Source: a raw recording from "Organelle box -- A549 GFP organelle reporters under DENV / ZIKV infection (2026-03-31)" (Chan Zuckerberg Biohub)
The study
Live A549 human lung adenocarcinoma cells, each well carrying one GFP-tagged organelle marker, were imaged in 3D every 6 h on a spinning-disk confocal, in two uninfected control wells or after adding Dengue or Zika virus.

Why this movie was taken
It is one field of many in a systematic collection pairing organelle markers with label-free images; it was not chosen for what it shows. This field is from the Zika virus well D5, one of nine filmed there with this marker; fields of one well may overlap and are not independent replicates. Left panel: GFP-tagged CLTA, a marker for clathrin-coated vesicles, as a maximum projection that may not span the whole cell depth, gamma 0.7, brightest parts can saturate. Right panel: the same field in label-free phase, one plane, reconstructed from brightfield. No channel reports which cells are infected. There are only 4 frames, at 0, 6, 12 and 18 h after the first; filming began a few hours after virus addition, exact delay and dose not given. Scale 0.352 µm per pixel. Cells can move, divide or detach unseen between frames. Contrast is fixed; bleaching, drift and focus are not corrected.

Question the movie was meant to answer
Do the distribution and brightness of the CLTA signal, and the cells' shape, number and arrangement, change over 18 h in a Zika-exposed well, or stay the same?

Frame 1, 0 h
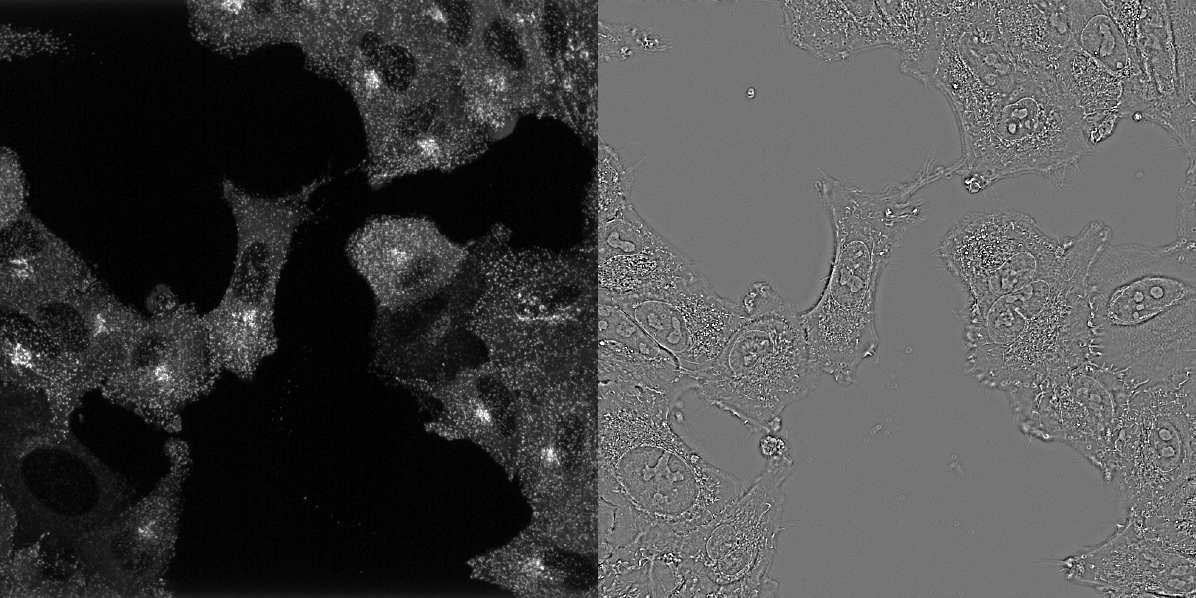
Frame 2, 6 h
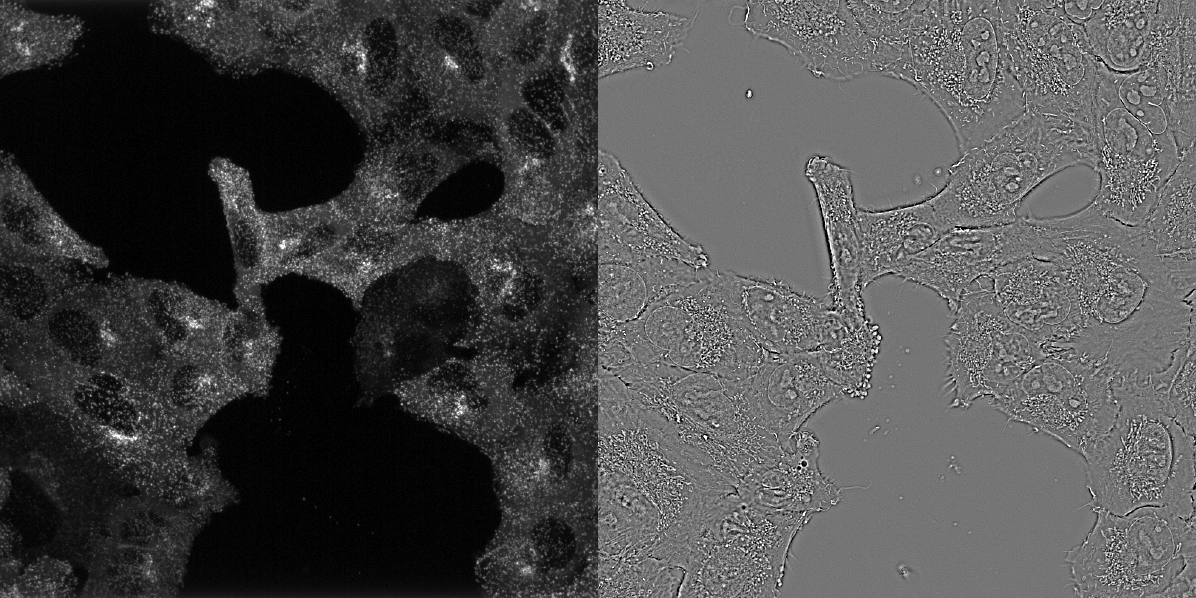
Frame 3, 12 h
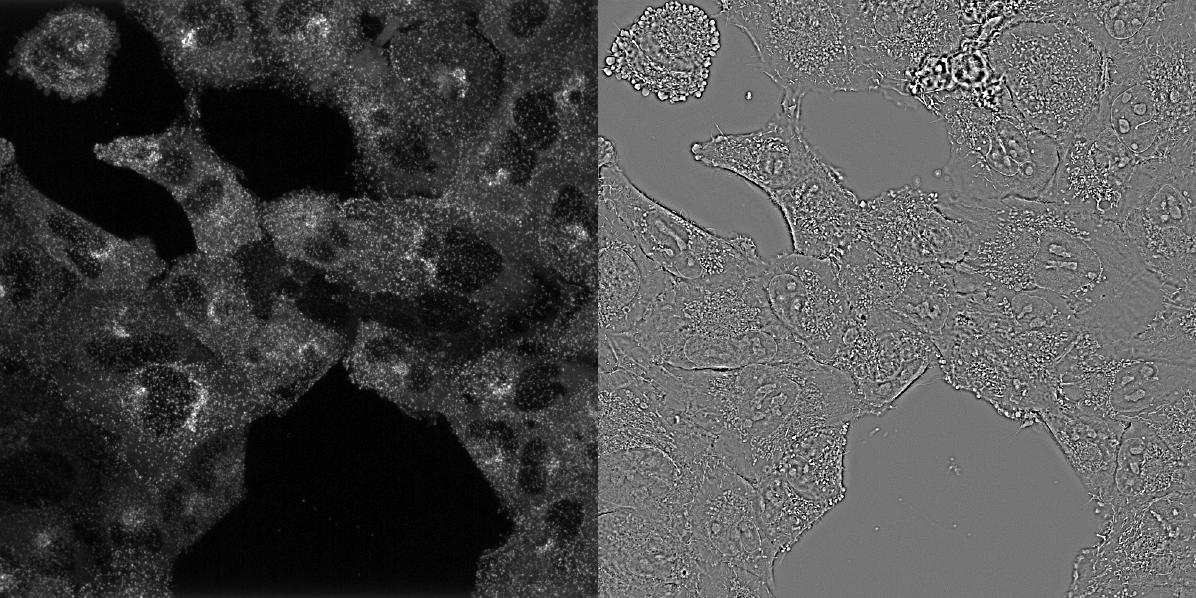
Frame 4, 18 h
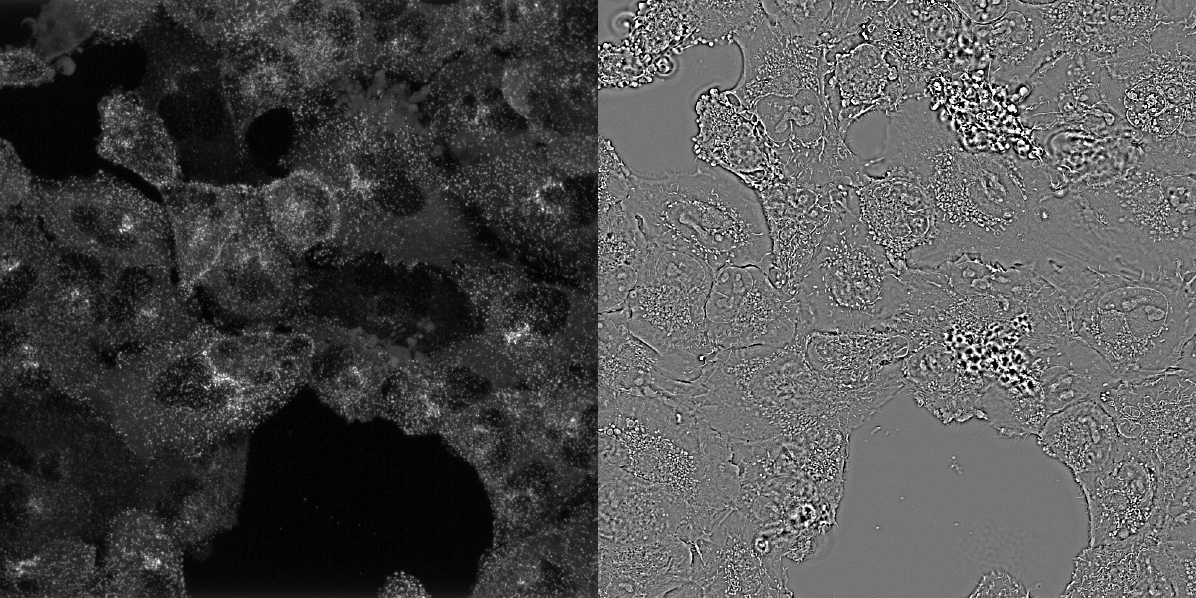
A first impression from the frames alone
Attached cells become granular as their juxtanuclear clathrin clusters loosen, while peripheral puncta persist. In label-free contrast the attached cells look coarser from 12 h. The notes measure strongly textured area rising from 22% to 39%, against 22–25% in control fields. By 18 h strongly concentrated CLTA clusters are about a third fewer, while scattered puncta remain. Clathrin therefore seems to change at the trans-Golgi or endosomal pool and not at the peripheral coats. Zika is known from other work to fill cells with ER-derived vacuoles. Crowding of the perinuclear space is my inference, and so is any causal link between the two changes. Granularity appears first at field level, but the same cell has not been followed through both changes.

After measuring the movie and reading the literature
Clathrin hubs weaken in virus-exposed cells
Over 18 hours the bright clathrin hub beside the nucleus became less concentrated in Zika- and Dengue-exposed wells (38 of 56 measured cells had a strong hub at the start, 11 of 58 at the end) but not in uninfected wells, and cells also grew grainier, yet the grainier cells were not the ones losing their hubs.

What stands against the finding comes first. No marker shows which cells are infected, each virus has one well, the projection may miss depth, and cells cannot be tracked across 6 h gaps. The proposed link between granularity and clathrin loosening was tested and came out against it.

In A549 cells clathrin forms a bright juxtanuclear hub, probably trans-Golgi and recycling endosomes (established knowledge, unmarked here), plus scattered puncta. In the Zika field the hubs fade into the surrounding signal by 18 h; control cells keep tight ones. Raw thresholds mislead, because controls dim equally. After dividing by local brightness, strong peaks fall by a third in the main field, 33-38% in two other Zika fields and 57% in the Dengue field, against +3, -4 and -19% in controls. Among cells with clean nuclei, a strong hub was present in 38 of 56 at 0 h and 11 of 58 at 18 h in virus fields, against 28 of 38 and 39 of 57 in controls. The main field is the weakest case: 8 of 10 to 5 of 12. Its hubs lose contrast without measurable spreading, and peaks at a lower threshold hardly change, so "weaken" is safer than "loosen". The decline is present by 6 h. Peripheral puncta fall 13%, as in controls, with constant spot shape.

Granularity rises from 23 to 38% of cell area in the main field with debris masked, and similarly in the other virus fields, not in controls.

Within single cells the two changes do not go together. Rough segmentation gave no correlation. With clean nuclei, granular cells kept more concentrated hubs (rho +0.39, 120 cell observations). That argues against ER-vacuole crowding as the cause.

Crowding or projection could have produced part of this: cluster area falls with cell cover even in controls (rho -0.83). At cover 0.66-0.76, 4 of 5 virus frames lie below both control frames, but the main field at 12 h equals control, and at lower cover the groups are alike. Infection as the cause is therefore inferred, at about 60%.

There is no source paper. Zika and Dengue are known to disperse GM130 at 48 h, and a review reports fragmented cis and trans Golgi in Zika-infected cells. What remains new is the clathrin marker, live timing, and separation from granularity. Replicate wells with TGN46, viral antigen and full stacks would decide it.

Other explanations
1. Crowding, or taller and overlapping cells in a projection that does not span depth. For: cover correlates with lower cluster area within controls (rho -0.83) and virus fields (-0.70). At cover 0.55-0.66 the groups are alike (virus 0.030-0.039, one control 0.035). The main field at 12 h (cover 0.74) equals control (0.032). Against: at cover 0.66-0.76, 4 of 5 virus frames (0.015-0.023) lie below both controls (0.032, 0.036). Time and cover are entangled and nuclear density was not matched. About 20%.
2. Well position or medium: one well per virus; shared by two separate virus wells but not excluded. About 10%.
3. Bleaching or dimming: explains the unnormalised fall in all conditions, not the normalised difference. About 5%.
4. Debris or defocus: the texture rise persists with debris masked and in the nearly debris-free Dengue field; puncta shape constant. Under 5%.
5. ER-vacuole crowding of the perinuclear space as cause of the weakening: predicts granular cells have weaker hubs; found zero or opposite. About 5%.

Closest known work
Nearest opened: PMC8648732 (passages): Dengue and Zika disperse GM130 (cis-Golgi) as a Golgi stress response, fixed at 48 h. Same: both flaviviruses alter a juxtanuclear secretory marker. Differs: cis-Golgi, other cells, fixed and late. Left as new: clathrin light chain, live, from 6 h of filming, with peripheral puncta as internal comparison.
PMC6213159 (opened, passages): review; fragmentation of cis and trans Golgi in Zika-infected cells; virion carriers not clathrin-coated. Differs: no clathrin time course.
PMC7381349 (opened, passages): Zika fragments mitochondria in RPE cells at 48 h; possible source of granules. Differs: no clathrin or phase texture.
PMC6249643 (opened, passages): label-free refractive-index gradient rises with vaccinia, herpes and rhinovirus. Differs: viruses and cells.
PMC9431523 (opened, little beyond abstract): Zika cytopathic kinetics in A549 by impedance; no organelles.
PMC7925091 (abstract only): hepatitis C fragments the Golgi.
PMC7697661 (abstract only): vacuoles in Zika-infected neural progenitors.

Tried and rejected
Unnormalised cluster threshold: controls fall equally. Texture thresholds 12 and 20: at ceiling; replaced by 40. Peak compactness: falls in virus fields (main 2.90 to 2.01), but control B8 also falls slightly (2.62 to 2.35) and the peak set changes with time. Tile 97th percentile: main 2.06 to 1.66, controls mixed (1.77 to 1.82, 1.81 to 1.88, 2.02 to 1.79); tile correlation with granularity is zero or positive. First nuclear segmentation: poor in crowded frames; repeated with shape filters, at the cost of only 10-25 cells in most frames and selection of clear nuclei. Not possible: tracking one cell through both changes, full stacks, replicate wells, infection state.

